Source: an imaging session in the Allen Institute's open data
# A fidget, a sprint and a group near the surface: how inhibitory cells in visual cortex follow the body and the film

This mouse was a sprinter. It covered about 1.5 km in 76 minutes while films played in front of it, and between runs it sat and fidgeted. The inhibitory neurons of its primary visual cortex made surprisingly little of the difference in effort. A fidget that moved the wheel a few millimetres recruited them as strongly as the first half second of a run. Running at 77 cm/s drove them no harder than running at 34 cm/s.

What mattered was whether the movement lasted, and where a cell sat. The start of a movement reached every recorded depth alike, whereas continued running raised activity most in the upper quarter of a millimetre. Closest to the surface, about a third of the inhibitory cells also shared a fluctuation of their own. When one film was shown over and over, this group quietened, and it sprang back when fresh clips returned. The other cells repeated their responses with almost no change.

## The circuit and the experiment

Inhibitory interneurons are a minority of cortical neurons, but they govern when and where the excitatory majority can be driven. Other work has sorted them into families. Parvalbumin cells inhibit cell bodies, somatostatin cells inhibit dendrites, and VIP cells mostly inhibit other interneurons. Neurogliaform cells and their relatives, common in and just below layer 1, spread slow inhibition over the dendritic tufts that receive feedback from other areas.

Here the calcium indicator jGCaMP8s was targeted to all inhibitory families together, in a six-month-old male mouse. No cell's family is known. A two-photon microscope sampled eight planes, each 400 µm across, 10.7 times a second. They held 554 usable cells: 284 upper cells at 32–144 µm (layer 1 and the top of layer 2/3), 153 middle cells at 192–234 µm, and 117 deep cells at 270–314 µm (roughly the bottom of layer 2/3).

The session belongs to a study of learning, but it involved no task or reward. The head-fixed mouse watched 55 clips once each. Midway through, it watched one 81-second film 20 times in a row. It ran for 60% of the session, at a median of 57 cm/s.

Activity below means fluorescence, and changes are percentages of a cell's average brightness. They are not firing rates. They allow for the focus, which drifted about 12 µm over the session and shifted about 1 µm whenever the mouse ran. Film times are set by the cells' responses to clip changes, which came two seconds after the logged times.

## A fidget recruits most of the network

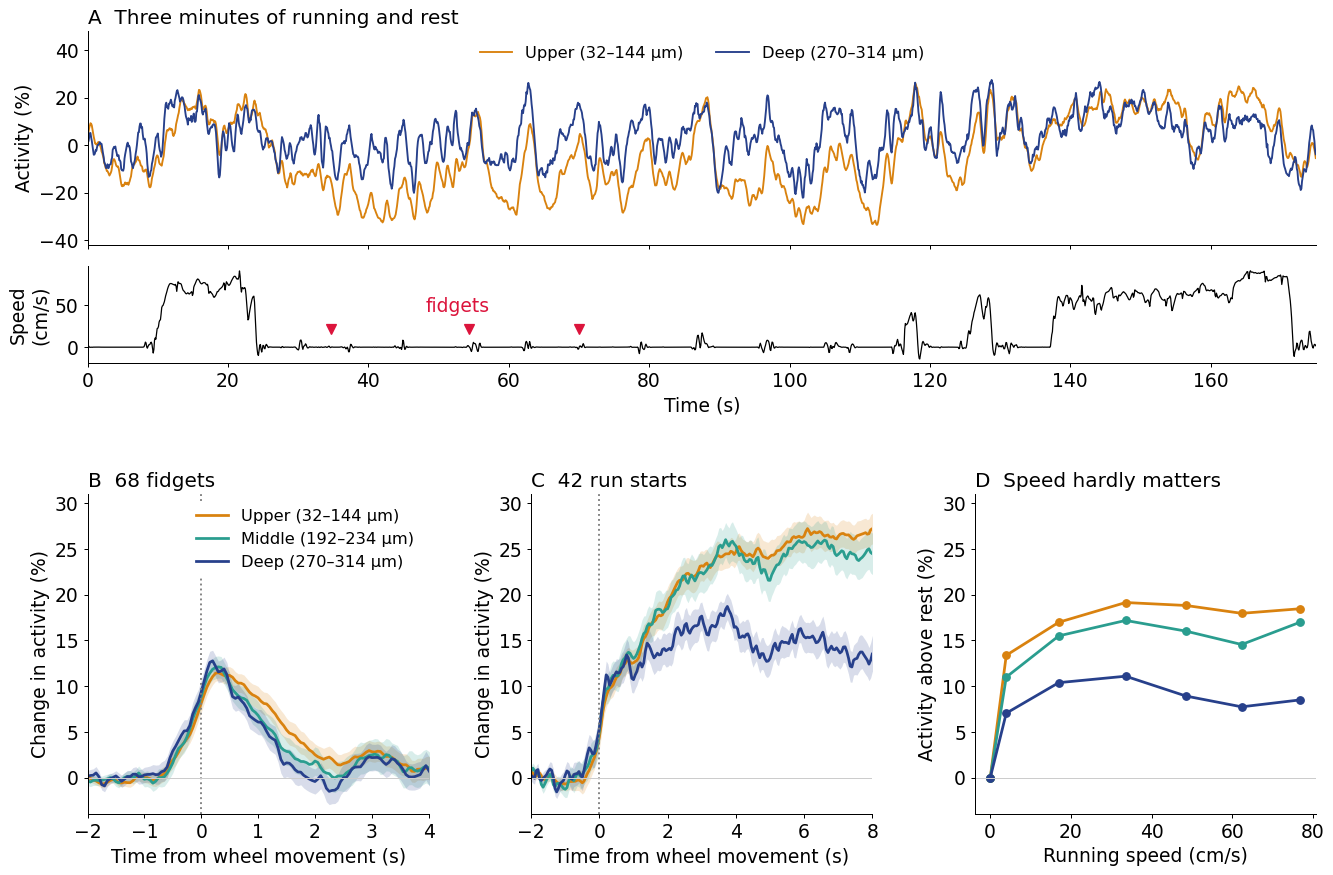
Rest was punctuated by small rocking movements of the wheel, and the interneurons surged with them (panel A, where triangles mark isolated fidgets under 5 cm/s). The session held 68 such fidgets, each after at least three seconds of stillness. The median one lasted 0.8 s and advanced the wheel 4 mm.

Population activity rose by 11% during a fidget (panel B; shading is the standard error across events). Over the same first 0.6 s of 42 sustained runs, when the wheel still averaged only about 4 cm/s, it rose by 10%. The faintest twitches, under 1 cm/s, raised it by just 3%. The fidget burst was significant in 78% of cells, and only three cells were suppressed. Its size was 11% in the upper, middle and deep cells alike.

The burst was under way about 0.45 s before the wheel was clearly moving (time zero in panel B). But the wheel was often already stirring, and the lead over its first fifth of a millimetre was only about 0.2 s. The burst peaked 0.25 s after time zero and had fallen by half at 1.3 s. The cells that responded most to fidgets also responded most to the start of a run (correlation across cells, 0.81). Fidget responses said much less about which cells would be active several seconds into the run (0.28).

The film did not cause the burst, which survived removal of the average film response. Stray light from the neuropil, the surrounding mesh of axons and dendrites, may inflate it. With that background subtracted in full, the typical rise was 8% and half the cells remained significant.

A plausible source is a broadcast signal of arousal or movement. Noradrenergic and cholinergic axons in cortex both become active before walking starts, and the noradrenergic signal then fades (Reimer and colleagues, 2016). That fits a brief burst indifferent to what follows. Neither transmitter was measured here, however, and the face or body may have moved before the wheel did.

## Continued running acts as a switch, most weakly at depth

When the movement became a run, the depths parted (panel C). Upper cells kept climbing, from 9% in the opening burst to 26% after four to eight seconds. Middle cells reached 24%. Deep cells went only from 10% to 14%.

The rise then sagged. In 18 runs that lasted over half a minute, population activity fell from 24% above its starting level at four to eight seconds to 14% at 20–30 s, although the mouse had not slowed. The cells or their inputs may adapt, and widening blood vessels could also absorb some light.

Across the session, 83% of cells were significantly more active with running and 6% less active. Running excited 88% of upper cells and suppressed 4%. Among deep cells it excited 66% and suppressed 13%. Dim and bright cells showed the same depth difference, and full neuropil subtraction preserved it, although the suppressed share of all cells ranged from about 2% to 10% with how much neuropil was removed.

Once the mouse was running, speed hardly mattered (panel D). Averaged over the session, activity stood 15% above rest at 17 cm/s, 17% at 34 cm/s and 16% at 77 cm/s. Above 20 cm/s, the typical cell's correlation with speed was −0.01.

Tissue movement was a real rival here. A cell's apparent liking for running depended substantially on whether the focus shift brightened or dimmed it (correlation of magnitude 0.51). Allowing for focus removed that dependence and left the widespread excitation intact.

Other work shows that running excites parvalbumin, somatostatin and VIP cells alike during visual stimulation (Pakan and colleagues, 2016). Cholinergic axons in visual cortex signal whether a mouse is running better than how fast (Yogesh and Keller, 2024), which makes acetylcholine a good candidate for the sustained rise. Its weakness at depth may reflect a changing mix of cell families. It is not a general rule: in front of a grey screen, parvalbumin cells show the opposite gradient, with deeper cells more often excited by running (Dipoppa and colleagues, 2018).

## A group near the surface shares a signal of its own

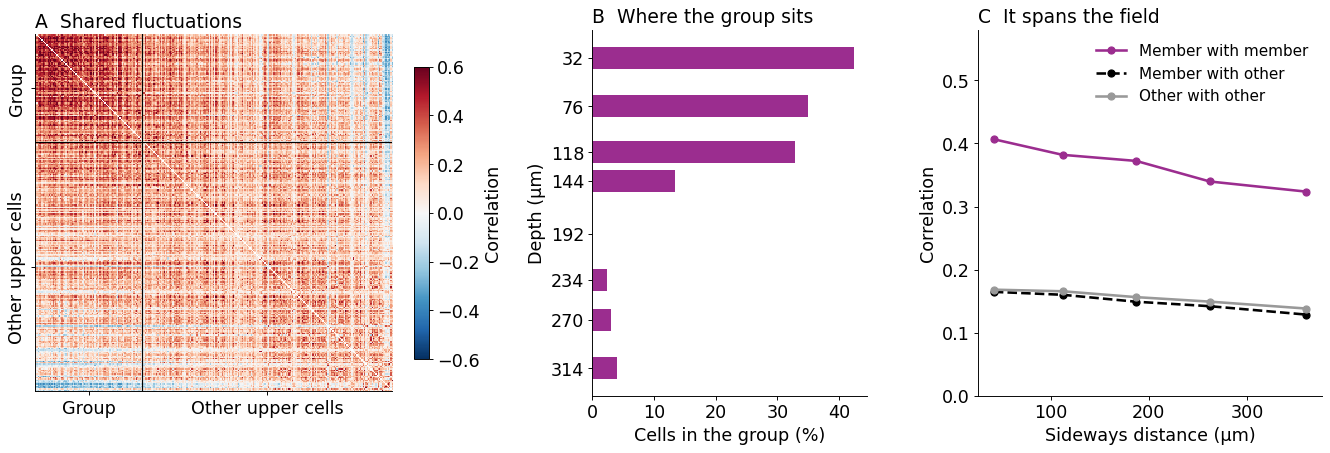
Interneurons also fluctuated together in ways that their average film response and running did not predict. The largest such fluctuation moved 98% of cells in the same direction and made up 16% of the unexplained variance. On top of it, 92 cells shared a second one.

These cells had a distinct address (panel B). They made up 42% of the interneurons at 32 µm, 35% at 76 µm, 33% at 118 µm and 13% at 144 µm. Only 6 of the 270 cells below that belonged.

Membership held over time. Of 91 cells picked out from the first ten showings of the film, 82 were picked out again from the last ten. In those later showings, upper members correlated with each other at 0.36 (panel A). They correlated with other upper cells at only 0.15, the same as those cells did among themselves. The group also stood out during the clips shown only once. Its edge was graded, with some cells partly attached.

Members were scattered among non-members and stayed coupled across the whole field (panel C). Two members more than 300 µm apart correlated at 0.32, about twice as strongly as a member and a nearby outsider. A local shadow or shared background cannot easily do this. The neuropil around members showed almost no such grouping (0.62 between members, 0.60 between members and others), and members in different planes were just as coupled. The excess also remained among pairs with equally similar film responses.

Members were nearly twice as bright as their neighbours, though the grouping held among bright cells alone. Their activity was somewhat slower and less repeatable: the film predicted 20% of their variance, against 28% for other upper cells. Over the session, running raised both sets equally.

My guess is that these are neurogliaform cells or their layer 1 relatives. The depth fits, interneurons of the same molecular type are known to fluctuate together (Bugeon and colleagues, 2022), and layer 1 interneurons are electrically coupled (Yao and colleagues, 2016). Superficial VIP cells are another candidate. A shared long-range input, or an aspect of arousal that the wheel misses, could supply the signal. If the guess is right, inhibition of the dendritic tufts can be adjusted over hundreds of micrometres, partly independently of the inhibition below.

## Every cell follows the film, and each in its own way

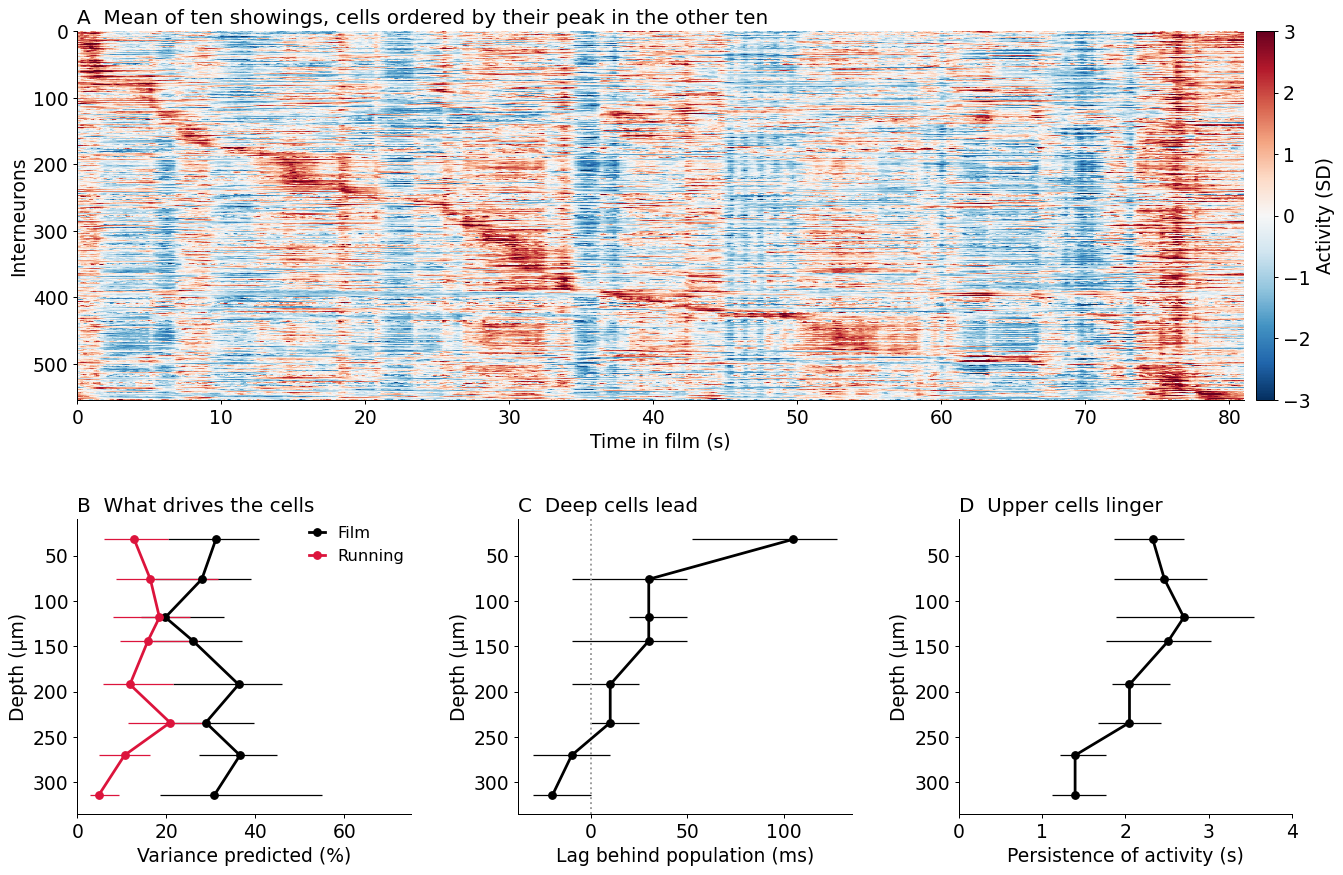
For all this bodily influence, vision was the stronger driver. All 554 cells repeated their response to the film more reliably than chance, and 552 still did with the neuropil fully subtracted. In showings held aside for testing, the film predicted 29% of the typical cell's variance, running 14%, and the two together 50%. The film beat running in 73% of cells, and running counted least in the deepest planes (panel B; points are medians and bars span the middle half of cells). The mouse did not reliably run at particular scenes.

The responses were broad. A typical cell moved between 70% and 134% of its average brightness and spent about two-fifths of the film in the upper half of that range. Some moments raised or lowered most cells at once, visible as vertical bands in panel A. Yet the strongest common pattern accounted for only 32% of the repeatable response, and ten patterns were needed to reach 80%. About a quarter of cell pairs had negatively correlated film responses.

That variety carried a great deal of information. From a single showing, the pattern across interneurons identified the correct half second of the film, out of 162, in 90% of cases, provided their shared fluctuations were discounted. Their average activity alone managed under 2%. Fifty deep cells scored 64%, and fifty upper cells 53%.

Interneurons are generally thought to pool the output of many nearby excitatory cells, which would explain the broad responses. The pools here probably differ from cell to cell, or are reshaped by inhibition between interneurons. Position contributed little: film responses correlated at about 0.21 for close neighbours and 0.18 for cells over 300 µm apart.

## Deep cells lead and upper cells linger

The rises and falls evoked by the film appeared first at depth (panel C). Timing could be compared in the 280 cells whose responses resembled the population's. Deep cells led the population by 20 ms, middle cells trailed it by 10 ms, and upper cells trailed by 30 ms. The gap between deep and upper cells was 50 ms, with a 95% interval of 30–60 ms. The 16 comparable cells at 32 µm came last, about 105 ms behind the population.

Each cell kept its place in this order between alternate showings (rank correlation 0.87). The scanning sequence cannot have produced it, because the shallowest and deepest planes were imaged at the same instant.

Upper cells also held their activity longer (panel D). The time over which a cell's signal lost half its resemblance to its earlier self was 2.5 s in upper cells, 2.0 s in middle cells and 1.4 s in deep cells.

The order matches the known flow of visual signals from layer 4 upward, with layer 1 also receiving later feedback. But these are lags of calcium signals, and a cell that clears calcium slowly will look both late and persistent. The neuropil also ran about 45 ms ahead of the population and leaked most into deep cells. Among cells that stood out equally from it, the gap was nearer 30 ms, and differences in calcium handling between families could account for much of that.

## Running changes the shape of the visual response

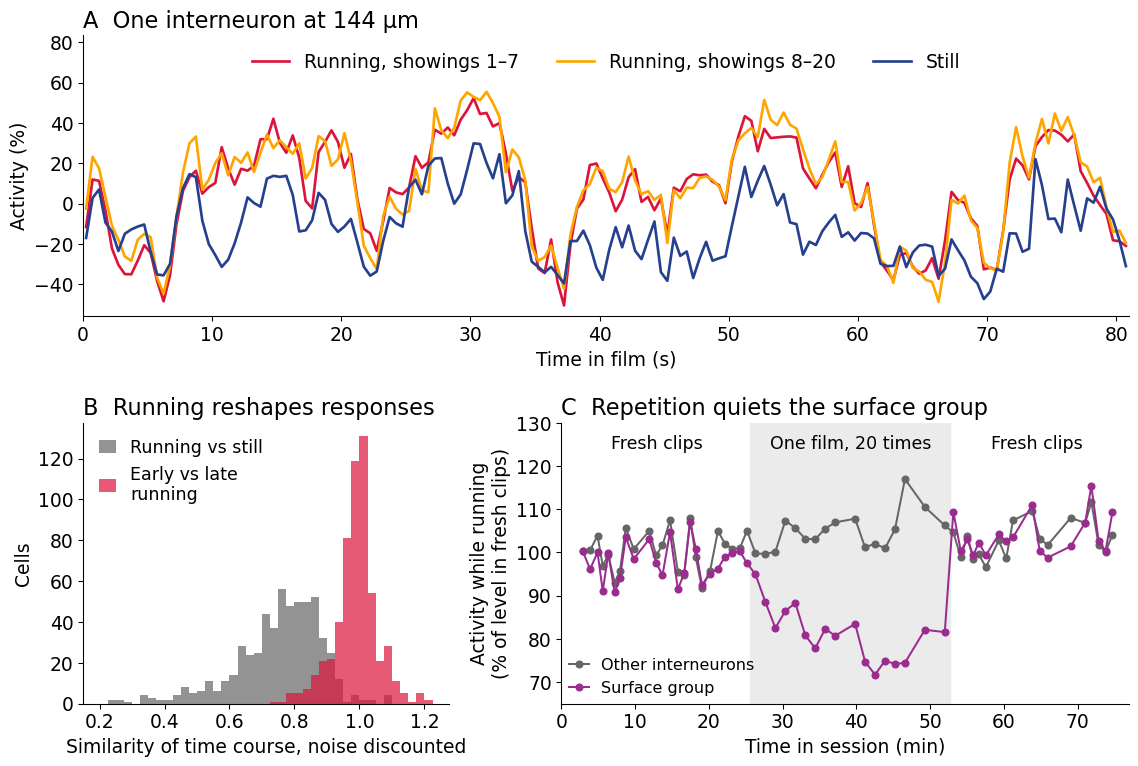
Running did more than lift activity. It enlarged the swings evoked by the film in 80% of cells, by a median factor of 1.23. This too favoured the surface, with a factor of 1.32 in upper cells and 1.12 in deep cells. Responses also became more repeatable. Two running showings correlated at 0.53 in the typical cell, and two still showings at 0.40. Given equally few examples to learn from, a readout identified the moment in the film 71% of the time during running and 44% at rest.

If running only added to a response and scaled it, the running and still time courses would have the same shape. Their similarity, with trial-to-trial noise discounted, would then be 1. It was about 0.8 (panel B). In the cell shown in panel A, running raised activity greatly in some scenes and not at all in others. Fast and slow running, by contrast, gave the same shape (1.00), so the switch-like behaviour extends to the visual response.

The two states still had much in common. Running responses served to identify moments seen at rest about as well as resting responses did (48% against 44%).

A probable mechanism is that running shifts the balance among interneurons that inhibit one another, so its net effect on a cell depends on the scene. Running is known to boost somatostatin cells for large stimuli and VIP cells for small ones (Dipoppa and colleagues, 2018). A plainer explanation remains open, because changes in gaze or pupil size during running would alter the image on the retina.

## Repetition spares most cells but quiets the surface group

Over twenty showings and 27 minutes, most cells kept their preferences. Running responses from the first seven showings and from the remaining thirteen had a similarity of 0.99 with noise discounted (panel B). Single running showings correlated at 0.54 when about three minutes apart and at 0.51 when about 16 minutes apart. Showings only three minutes apart but in different states correlated at just 0.37. The mouse ran less in the later showings, so state could easily have passed for drift (Sadeh and Clopath, 2022).

The surface group behaved differently (panel C; each point is the median cell during running in one clip or showing). It met the first showing much as it had the earlier clips, then faded, losing 13% by the third. Over the last ten showings the typical member was 17% less active than in the first, while other interneurons were 5% more active. The group faded at rest too. Its film-evoked swings shrank by about a quarter, and their shape shifted slightly (similarity 0.94).

When fresh clips returned, the group recovered within the first one and stayed up. Its activity during running jumped by 29%, with 98% of members rising, while other cells dipped by 4%. Bleaching and focus drift cannot explain so abrupt and selective a recovery. Nor was the slow fade all that bound the group, since members also fluctuated together from second to second.

This looks like habituation, although only one film was repeated. In other work, layer 1 interneurons of auditory cortex respond less to repeated sounds that predict nothing (Abs and colleagues, 2018), and VIP cells in visual cortex are driven by novel images but suppressed by familiar ones (Garrett and colleagues, 2020). Either candidate family would therefore fit. My guess is that a long-range input signalling novelty or interest weakens as the film becomes familiar.

## What this suggests about the circuit

In this one column of one mouse, most interneurons carried a detailed and stable account of the film. Added to it were three other influences with different reach. A brief signal at the start of even a small movement touched every recorded depth. A longer running signal favoured the upper and middle cells. A third signal bound together a subset of cells near the surface, which faded as the film repeated.

The recording cannot say what these do to excitatory neurons, since more activity in interneurons that inhibit other interneurons can mean less inhibition overall. It does make testable predictions: the surface group should prove to be largely one molecular family and should fade with any repeated film, and the cells that fidgets recruit should span several families.

